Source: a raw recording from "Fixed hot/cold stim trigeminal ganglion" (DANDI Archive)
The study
Larval zebrafish were imaged by two-photon microscopy while flowing water was warmed and cooled in a fixed sequence, to study how neurons respond to hot and cold. The target is the trigeminal ganglion, which holds the head's somatosensory neurons; several planes were recorded per fish, each with its own run.

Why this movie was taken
It is one recording of that collection, not chosen for its content: fish 60, 5 days old, nac -/-; Elavl3-H2B:GCaMP6s, plane index 0. Nuclear GCaMP6s brightens as calcium rises. The field can include neighbouring brain and ganglia; no labels identify structures. 'vglut' in the file name may mean a second label (unsure). Single panel, 0-1073 s, 198 frames, each averaging 13 raw frames (5.4 s), so brief events are blurred. Pixels 0.434 µm; fixed contrast; no motion or bleaching correction; sideways or depth shifts can mimic activity. Water: about 24 °C at start, 19.5 at 83 s, 24 at 110 s, 29 by 168-180 s, 32 at 226 s, about 31 until 311 s, 19 by 433-502 s, 24-25 at 548-632 s, 31 at 668-744 s, 24 by 879 s, 19 at 934-976 s, 27.6 at 1028 s, 25.4 at 1057 s, 28.5 at the end.

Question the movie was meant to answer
Does nuclear fluorescence change with water temperature, and if so in which cells and when?

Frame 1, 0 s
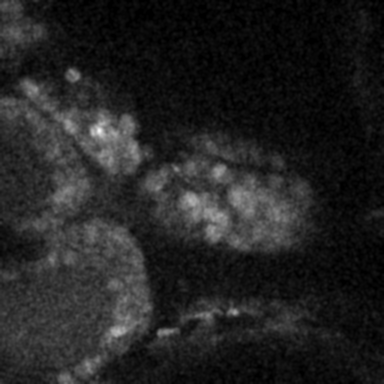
The trigeminal ganglion carries touch, temperature and noxious signals from the skin of the head. Each neuron sends one branch to free endings in the skin and another into the hindbrain. The larger oval cluster of nuclei, lying apart from the brain, is probably this ganglion. The smaller, compact group against the brain may be part of it or a neighbouring cranial ganglion, such as the anterior lateral line or facial. The rounded, cell-rimmed tissue is brain, and the thin bright arc is probably the edge of the eye.

In other larval zebrafish work, warming excites some trigeminal neurons and suppresses others, and channels such as TRPV1 and TRPA1 contribute to thermal and chemical nociception. Here the water will swing between about 19 and 32 °C, testing whether individual neurons follow warmth, cold or the rate of change. Firing admits calcium, which reaches the nucleus and brightens GCaMP6s with a lag of seconds.

At about 24 °C, before the first cooling, nuclei in both ganglia already differ in brightness, with a few standing out. One frame cannot separate ongoing firing from differences in reporter expression or focal depth, so this pattern serves only as the baseline.

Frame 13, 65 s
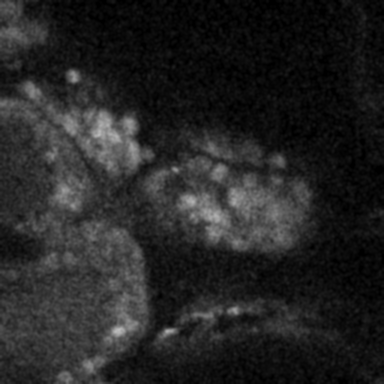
A few neurons probably begin to respond to cooling before any broad response appears, as the water moves from about 24 °C toward its first cold point. By 54-65 s a nucleus on the margin of the larger, probably trigeminal cluster, on the side away from the eye, climbs steadily to nearly twice its starting brightness. Two outer nuclei of the smaller ganglion start to rise with it, by about 40-80% at 65 s. Most other nuclei keep their relative brightness, so no wave of cold-driven firing sweeps either ganglion. The rises are graded and shared by separate cells while neighbours stay flat, so early cold activation fits better than a depth shift, although one cooling ramp cannot settle it.

An interior nucleus of the smaller ganglion does the opposite. It is the brightest cell there at the start, dims unevenly and no longer stands out by 65 s. Its decline starts before the water has cooled much, so it may be spontaneous firing that subsides, or a neuron that prefers warmth and is losing its drive.

A nucleus at the larger cluster's brain-facing end also fades into a dark-centred patch, and there a small depth shift is a fair explanation.

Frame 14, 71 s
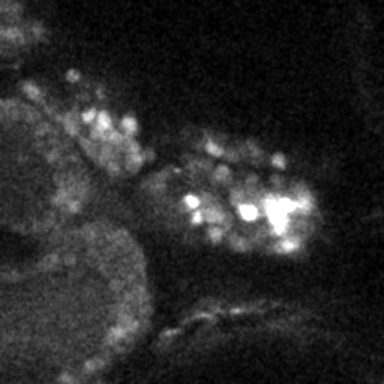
A subset of neurons in the larger, probably trigeminal ganglion fires strongly and almost together, letting in enough calcium to drive nuclear GCaMP6s from near baseline to display saturation within one 5.4 s step. The strongest responders crowd the end farthest from the brain, with one just inside them and two at the brain-facing side. The saturated patch probably merges several nuclei, so they cannot be counted. Nuclei lying between the responders mostly change by less than a third, so this is selective recruitment and not a depth change.

A second set joins at the same time. Three outer nuclei of the smaller ganglion reach about two to four times their starting level, and nuclei on the larger ganglion's far-end margin and on its margin away from the eye rise similarly. Some of these were already climbing at 65 s, which fits graded cold recruitment.

The water is near 20.6 °C and still falling, so cold or cooling could drive both sets. The tissue also jolts by under a micrometre, so touch, flow or a body movement could explain the abrupt synchrony of the saturated group.

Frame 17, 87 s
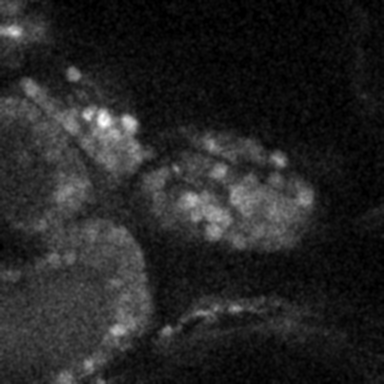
Two groups of neurons now separate by how long their calcium stays high. In the larger, probably trigeminal ganglion, the cells that saturated at 71 s lose about half their signal or more by 76 s in most places and largely merge with their neighbours by 82 s, while the water is still cooling. A brief burst followed by calcium extrusion and buffering fits this, so sustained firing that tracks absolute cold is unlikely in them.

A second group stays active through the cold point. The three outer nuclei of the smaller ganglion peak at 76-82 s, and one of them reaches nearly five times its baseline. The larger ganglion's far-end nucleus and two nuclei on its margin away from the eye peak at about 76 s and are still raised at 87 s. Their slower rise and fall around the 19.5 °C minimum makes them the better cold candidates, although a common stimulus followed by slow calcium clearance would look similar.

The tissue also shifts slightly, so small changes elsewhere are uncertain, but a shift alone would not separate two groups of cells in the same plane.

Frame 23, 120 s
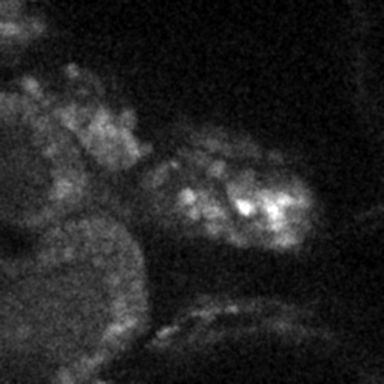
A group of neurons in the outer half of the larger, probably trigeminal ganglion fires strongly again, just after the water has rewarmed to about 24 °C. The group stays quiet through the rewarming from 19.5 °C. Two spots in the outer half brighten faintly at 114 s; by 120 s, one compact nucleus and a merged patch nearer the far end are two to four times their resting level, with a weaker rise along the margin. One brain-facing cell joins weakly.

The active cells lie where those of the 71 s burst did, so the same group has now fired in cooling and after rewarming, and cold-specific activation becomes less likely. They may respond to temperature change in either direction, to warmth, or to touch or movement. Nuclei between them change little at that moment, so a slight tissue shift cannot easily explain the surge.

The cold candidates behave differently. The smaller ganglion's three outer nuclei and the marginal trigeminal cells lose most of their extra calcium by 98-103 s as the water warms, and apart from a brief rise at the far-end cell, which sits beside the bursting patch, they are not recruited again.

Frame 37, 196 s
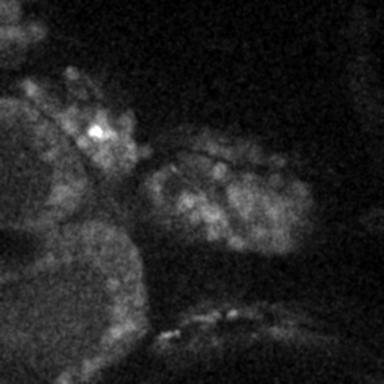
The same outer trigeminal neurons fire in a series of short bursts as the water warms, so they do not follow warmth continuously. They flash weakly at 136 s near 24 °C, strongly at 158 s near 27 °C, fall almost to baseline at 163 s, fire again at 169-174 s near 29 °C and are dim by 185 s, although the water stays warm. Nuclei between them mostly keep their brightness during these bursts, so a strongly labelled layer moving into focus is not the main explanation. Body movement, touch or a heat-triggered reflex could still time them.

An interior nucleus, or tight pair, in the smaller ganglion behaves like a true warm response. It rises gradually from about 131 s, brightens clearly between 158 and 169 s, saturates by 185 s and holds through 196 s, whatever the bursting group is doing. Sustained firing that increases with warmth fits best, though one warming ramp cannot exclude spontaneous activity. A second nucleus nearer the brain-facing tip brightens only briefly, at 174-180 s. A brain nucleus also becomes more active during this warming, perhaps through thermal input.

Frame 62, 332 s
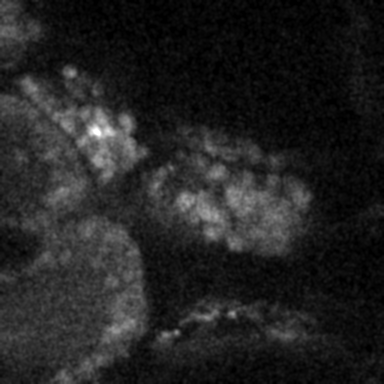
The hottest phase drives two kinds of warm activity, one sustained and one repetitive. In the larger, probably trigeminal ganglion, the outer group flashes again and again, at about 218, 229, 240, 251, 261-267, 289, 305 and 321 s, returning close to baseline between most flashes. Successive bursts are smaller than the one at 218 s, and none has followed 321 s by the time cooling is under way. Repeated bursts that weaken in sustained heat fit this better than a steady temperature readout. Most come with no clear tissue jolt, so depth shifts cannot explain them, though small movements remain possible triggers.

In the smaller ganglion, the interior warm neuron stays saturated or nearly so throughout, which fits tonic warm firing, although saturation hides any adaptation. A second nucleus nearer the brain-facing tip rises from about 202 s, jumps by 223 s near 32 °C, weakens after about 305 s and is much dimmer by 332 s, as expected of a neuron with a higher heat threshold. A third nucleus at the tip stays moderately raised from about 240 s.

Two brain nuclei flicker brightly during the heat and quieten by about 310-330 s; they may receive heat-driven input.

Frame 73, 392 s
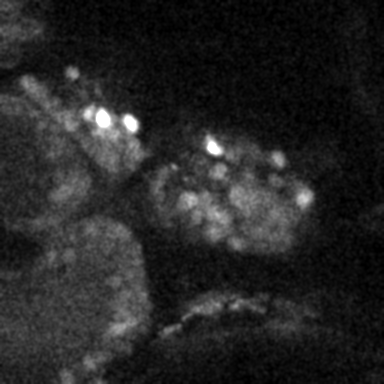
Cooling from about 31 °C recruits a sparse set of neurons one after another, the clearest cold-associated response so far. In the smaller ganglion, an outer nucleus ramps up from about 343 s and saturates by 370-381 s; a second follows at 381 s and a third starts to rise by 387-392 s. These are the positions of the three outer nuclei that brightened around the first cold point, so repetition now favours cold over slow calcium clearance.

In the larger, probably trigeminal ganglion, a nucleus on the margin near the smaller ganglion climbs from 343 s to saturation, while a nucleus farther along that margin and one at the far end rise steadily without saturating. All three also rose at the first cold point. Staggered, sustained ramps fit graded recruitment during cooling better than a single touch. Teleosts lack TRPM8, the mammalian cold sensor (PMC8857925), so another channel must act here.

The outer group that burst at 71 s stays dim, weakening its cold candidacy, though the water has not reached 19 °C. The warm neuron beside these cold cells loses about half its signal by 370 s, as expected if warmth drives it. A slight depth change blurs other nuclei but cannot explain these selective rises.

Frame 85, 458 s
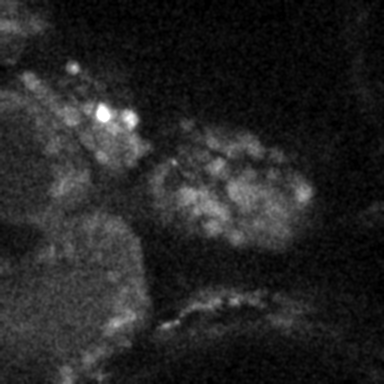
The cold-activated neurons fall silent at different times as the water reaches and holds about 19 °C, so they seem to adapt to different degrees. The neuron on the trigeminal margin near the smaller ganglion stays saturated or nearly so until about 425 s, declines as cooling nears its end and is lost among its neighbours by 452 s, so it probably reports falling temperature more than absolute cold. The far-end neuron peaks around 403-430 s and fades more slowly. Two further nuclei on the margin away from the eye join late, peaking near 425 s at about 19.5 °C.

In the smaller ganglion, two outer neurons remain saturated through 447 s, well into the cold hold. By 458 s one is still saturated, while the other has dimmed and the weaker third, which peaked at about 425 s, has lost most of its signal. This sustained calcium suggests a slower-adapting cold signal, although saturation hides early decay.

One interior trigeminal neuron fires at 409-419 s and takes until about 430 s to clear its calcium, and a nucleus at the smaller ganglion's tip flashes with it at 409 s. The outer group that burst at 71 s stays dim even at 19 °C, so cold alone is unlikely to drive it.

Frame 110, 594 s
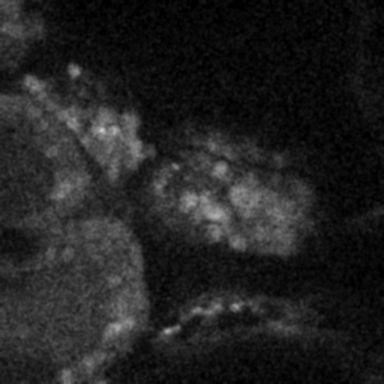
The last cold-activated neurons fall silent, and most of that decline comes before the water rewarms. In the smaller ganglion, the most persistent outer neuron is still saturated at about 479 s but clearly dimmer at 501 s, with the water still near 19 °C. Its outer neighbour fades ahead of it, and the far-end trigeminal neuron weakens between 479 and 501 s. Even these slower cells therefore seem to adapt to sustained cold, probably as cold-driven current or excitability declines and calcium is cleared. By 523 s, during rewarming, all three have largely merged with their neighbours.

Neither ganglion shows a strong response to the return to 24-25 °C. The outer trigeminal group does not burst once between 458 and 594 s, so rewarming from cold to 24 °C is not enough to trigger it, and its last bursts were all in hotter water. One neuron near the smaller ganglion's brain-facing tip brightens briefly at 539-545 s.

At 594 s, two interior nuclei in the smaller ganglion stand out modestly at steady temperature. The tissue's outline and sharpness also change, so a depth shift is as likely as spontaneous firing.

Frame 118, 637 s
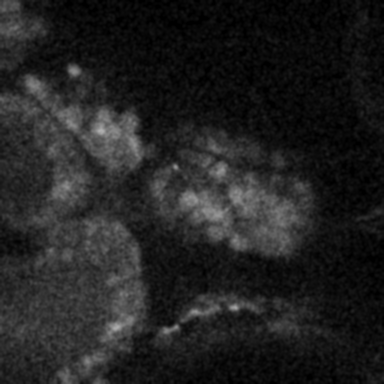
Both ganglia stay near baseline while the water holds at 24-25 °C, and neither responds clearly in the first seconds of the new warming. The earlier cold-activated neurons do not reactivate, and the outer group of the larger, probably trigeminal ganglion produces no burst like those at 71, 120 and 218 s. This quiet suggests that the strong calcium rises depend mainly on temperature change or on more extreme temperatures. It does not prove silence, because steady low-rate firing may barely change nuclear GCaMP6s.

In the smaller ganglion, the two interior nuclei that stood out at 594 s vary in prominence; one remains modestly bright at 637 s while the other blends with its neighbours. The ganglion's tip and the brain nuclei also change shape or sharpness, so a depth shift now looks likelier than spontaneous firing. The stable baseline makes the coming heat step a useful repeat test of the warm candidates.

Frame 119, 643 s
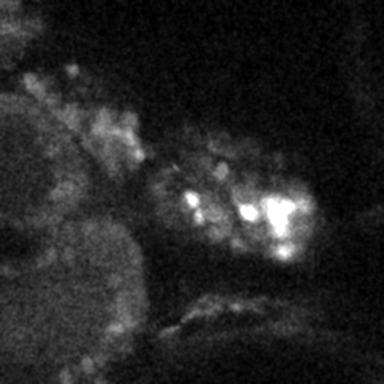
A selective set of neurons in the larger, probably trigeminal ganglion fires strongly and nearly together early in the new warming, at about 27 °C. Within one 5.4 s step, nuclear GCaMP6s saturates in a merged outer patch and a compact nucleus just inside it. One brain-facing nucleus also saturates, its neighbour brightens less, and a nucleus at the outer margin joins in, while cells between them change by less than about a fifth.

The layout is that of the 71 s burst, so many of the same neurons are involved. That burst came in cooling, but every later one came at about 24 °C or warmer, and the group stayed silent from 327 s through the whole cold phase and the 24-25 °C hold. Warmth therefore seems to permit or promote these bursts, without setting a steady firing level. A simple response to the rate of temperature change is unlikely. Heat-triggered movement, touch or flow could still time them, because the tissue jolts by a fraction of a micrometre here.

In the smaller ganglion, nuclei on the outer margin roughly double at the same moment while most others do not, so a few of its cells probably share this burst.

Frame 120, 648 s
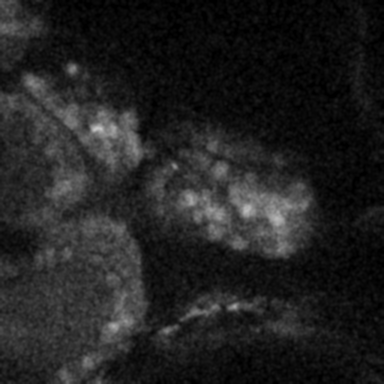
The outer group of the larger, probably trigeminal ganglion does not keep firing strongly as the water warms through about 28 °C. The merged patch, the compact nucleus and the brain-facing pair all fall from bright or saturated to only modestly above their neighbours within one 5.4 s step. Faint brightness remains at the compact nucleus and inside the former patch, as expected if calcium is clearing after a brief burst.

This collapse is quicker than after 71 s, so firing probably stopped sooner. Its speed is within the indicator's reach: in another larval zebrafish study, H2B-GCaMP6s responses were modelled with a decay of about 2 s (PMC7694941). The tissue also moves slightly, but nuclei between the bursting cells barely changed in either frame, so refocusing adds little to the rise and fall.

In the smaller ganglion, the outer-margin nuclei that brightened at 643 s dim in the same step, which again ties them to the burst. The interior warm nucleus instead starts to brighten. It could be starting a warm response; persistence as the water approaches 31 °C would be the test.

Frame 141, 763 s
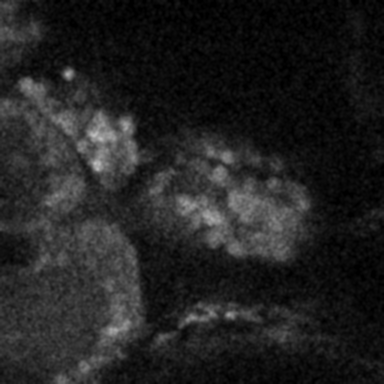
Warm-active neurons in both ganglia respond again to the 31 °C step, the best repeat of a warm response so far. In the smaller ganglion, the interior warm neuron climbs from 648 s, peaks around 681-692 s and blends with its neighbours by 724 s, still at 31 °C, so it adapts. Refocusing does not explain a rise and fall lasting a minute. A second nucleus near the brain-facing tip, where the higher-threshold neuron lay, rises at 664-675 s as the water reaches about 30-31 °C, wavers, then saturates abruptly at 741 s and is still partly raised at 763 s as cooling begins. Its first rise fits a high heat threshold; the late surge, in steady heat, is harder to tie to temperature.

In the larger, probably trigeminal ganglion, the outer patch, compact nucleus and outer-edge nucleus burst strongly at 675 and 692 s and more weakly at 724 and 746-752 s, falling close to baseline between. A brain-facing nucleus joins some of them. Recurrence during steady heat argues against a response only to the onset of warming and favours intermittent bursts in hot water, which weaken with time. Nuclei on the smaller ganglion's outer margin brighten with the 675 and 692 s bursts.

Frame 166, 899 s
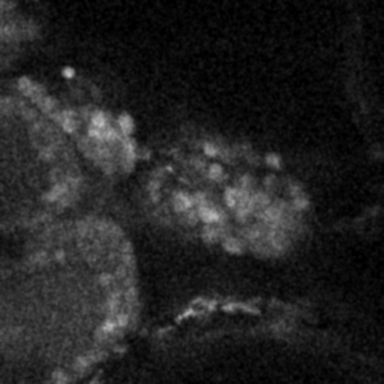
The return from 31 to 24 °C recruits cold-associated neurons weakly and one after another. In the larger, probably trigeminal ganglion, a nucleus on the margin away from the eye, raised since about 750 s, peaks at three times its baseline around 790-800 s and fades by 828 s. In the smaller ganglion, the protruding outer nucleus, one of the earlier cold candidates, rises from about 795 s, peaks at 822 s and subsides by 855 s. Both rise during the steep part of the descent, about 0.09 °C/s, and fade once it slows to 0.02 °C/s, although the water is still getting colder. That fits dependence on cooling rate, though adaptation could contribute.

Another outer nucleus flashes at 866-871 s. As cooling steepens again toward 19 °C, a trigeminal nucleus farther along the margin climbs from 887 to 899 s; the gradual rise in single cells makes a tissue shift an unlikely cause.

The outer bursting group fires once more at 779 s, near 29 °C, and then stays dim through all the cooler water. The late warm neuron in the smaller ganglion fades slowly, and is only slightly raised by 795 s.

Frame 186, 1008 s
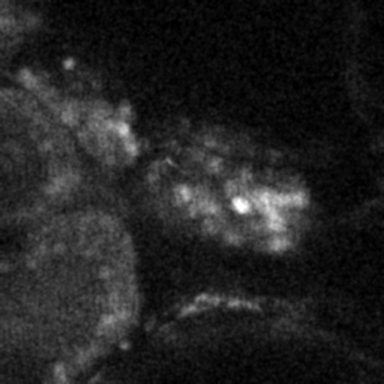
The cold-associated neurons fire again on the final cooling, then adapt, before the outer trigeminal group bursts during rewarming. In the smaller ganglion, an outer nucleus ramps up by 915 s; by 937 s, near 19 °C, it is saturated, the protruding nucleus is close to it and the third is raised. The protruding cell weakens by 953 s, and both it and the saturated cell fall clearly by 970 s, still in the cold. The third lasts longer, peaking around 948-958 s and fading from about 970 s; all are at baseline by 997 s as the water warms. This third recruitment strongly supports cold activation with adaptation. A marginal trigeminal neuron toward the far end peaks around 931 s at about seven times its baseline and fades in parallel. Another on the same margin spikes at 931 s, and the far-end nucleus rises more modestly. An isolated nucleus beyond the smaller ganglion's outer cells fires in separate episodes, the last at 980 s.

By 1008 s, near 26 °C, the compact nucleus saturates and the branching outer patch brightens, having been dim at 1002 s. The 502-548 s rewarming, which caused no burst, stopped at 24 °C, so a need for warmer water could explain both. Movement-related firing remains plausible. Outer-margin nuclei of the smaller ganglion brighten together with the burst.

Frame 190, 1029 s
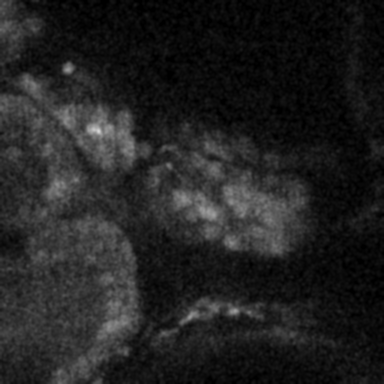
The outer group of the larger, probably trigeminal ganglion produces two surges about 11 s apart as the water warms from about 26 to 27 °C. The compact nucleus and branching patch dim by 1013 s, saturate at 1019 s with a brighter brain-facing nucleus and the far outer edge, then fall to a small remainder by 1024 s. Repetition during one smooth warming ramp argues against a graded temperature readout and favours discrete bursts, perhaps accompanying movement, since the tissue also moves slightly. Most nuclei between the active cells change by less than a fifth, so refocusing plays little part, and a fall over 5 s is ordinary for this indicator once firing stops.

In the smaller ganglion, several outer-margin nuclei brighten at 1019 s and most have faded by 1024 s. The strongest lies just beyond the protruding cold neuron, which itself does not change, so this is a separate burst-linked group and the cold neurons stay silent in warmth.

The interior warm neuron rises gradually from its cold-phase low, from 1013 s to its highest at 1029 s, near 27.6 °C. Its slow course differs from the bursts and suits renewed warm activation, though it is modest.

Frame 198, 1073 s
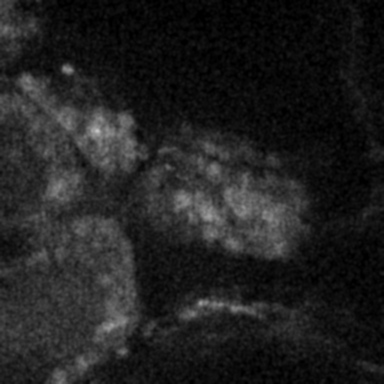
Cells in both ganglia follow different time courses as the water dips from 27.6 to about 25.4 °C, then rewarms to 28.5 °C. In the larger, probably trigeminal ganglion, part of the outer group bursts again at 1046 s: the compact nucleus, one beyond it, one at the far outer edge and a brain-facing nucleus brighten and fade by 1051 s. They begin to rise at 1057 s, peak more strongly at 1062 s, early in the rewarming, and fade by 1068 s. Most of the merged patch joins only weakly, so membership varies between bursts. These bursts do not encode temperature level, but they keep to warm water; arousal, movement or touch probably sets their timing.

A nucleus on the margin facing away from the eye instead rises gradually from 1040 s, stays bright from 1046 to 1057 s, between bursts too, and fades by 1068 s as the water warms. The nucleus at this place also rose in the earlier coolings, so a response to falling temperature, even at 25-27 °C, is likely.

In the smaller ganglion, the warm neuron declines from 1035 s to baseline by 1057 s and partly recovers at 1073 s. Losing its signal during cooling and regaining it on rewarming supports warm sensitivity. The cold candidates stay quiet, as expected above 25 °C.

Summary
Somatosensory neurons of the head turn skin stimuli into firing, and the calcium that enters brightens nuclear GCaMP6s. Here sparse groups of neurons in two ganglia followed different rules. In the smaller ganglion, of uncertain identity, three outer nuclei rose strongly around the first cold point (71-87 s), during cooling from 31 °C (about 343-458 s) and on the final cooling (915-980 s). In the last two they dimmed largely while the water was still near 19 °C, so they adapt. Nuclei on the far-end margin and the margin away from the eye of the larger, probably trigeminal ganglion did much the same. Interior nuclei of the smaller ganglion preferred warmth: one was saturated or nearly so from about 185 to 338 s and rose again at 648-713 s, and a second was active in the hottest water.

An outer trigeminal group, often with a brain-facing nucleus, produced about 23 brief bursts. Apart from the first, at 71 s in cooling near 20.6 °C, they came in water at about 24 °C or warmer. There were none from 327 to 637 s or from 785 to 1002 s.

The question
Yes, nuclear fluorescence changes with water temperature, but in few cells and with different timing. The best cold evidence is the outer nuclei of the smaller ganglion and the marginal trigeminal neurons, active in all three strong coolings, with a weaker response near 790-830 s. The best warm evidence is the interior neuron of the smaller ganglion, which rises in warmth, falls in cooling and adapts during the second heat hold; a second neuron there is active mainly at 223-321, 664-675 and 741 s. The outer trigeminal bursts do not grade with temperature but concentrate in warmth: 18 of 23 came at 26 °C or above, where the water spent 41% of the recording. Saturation, averaging and few repeats prevent firm thresholds or cell counts, and cell identity across repeats is judged by position.

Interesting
1. The outer trigeminal group bursts almost together, about every 11-16 s through much of the first heat phase, yet is silent in the long cold and 24-25 °C phases. Warmth may excite these cells directly, or heat may provoke movements that touch-sensitive cells report. I am confident of the bursts, because nuclei between them change little, and moderately confident of the link with warmth, given the 71 s exception. Some of the strongest bursts came with small tissue jolts and many did not. Tail tracking, paralysis and a calcium-insensitive nuclear label would separate these.

2. Cooling cells may encode rate as well as cold. During the return from 31 to 24 °C, the protruding outer cell of the smaller ganglion and a marginal trigeminal cell rose while cooling ran at about 0.09 °C/s and faded as it slowed to 0.02 °C/s, although the water was still getting colder. The marginal cell also rose in the last short dip from 27.6 to 25.4 °C. Adaptation could give the same course, so this is tentative. Ramps with matched endpoints and different speeds, in random order, would test it.

3. Opposite thermal preferences sit side by side in the smaller ganglion, cold neurons outside and warm neurons inside, with burst-linked nuclei at its outer margin. This could reflect skin territory, birth order or subtype, or thermosensitivity in another cranial ganglion. I am moderately sure of the layout in this plane; recordings from two other fish given nearly the same sequence also show separate warm-active and cold-active cells. Volumetric imaging, single-cell tracing and trigeminal or lateral-line markers would test it.

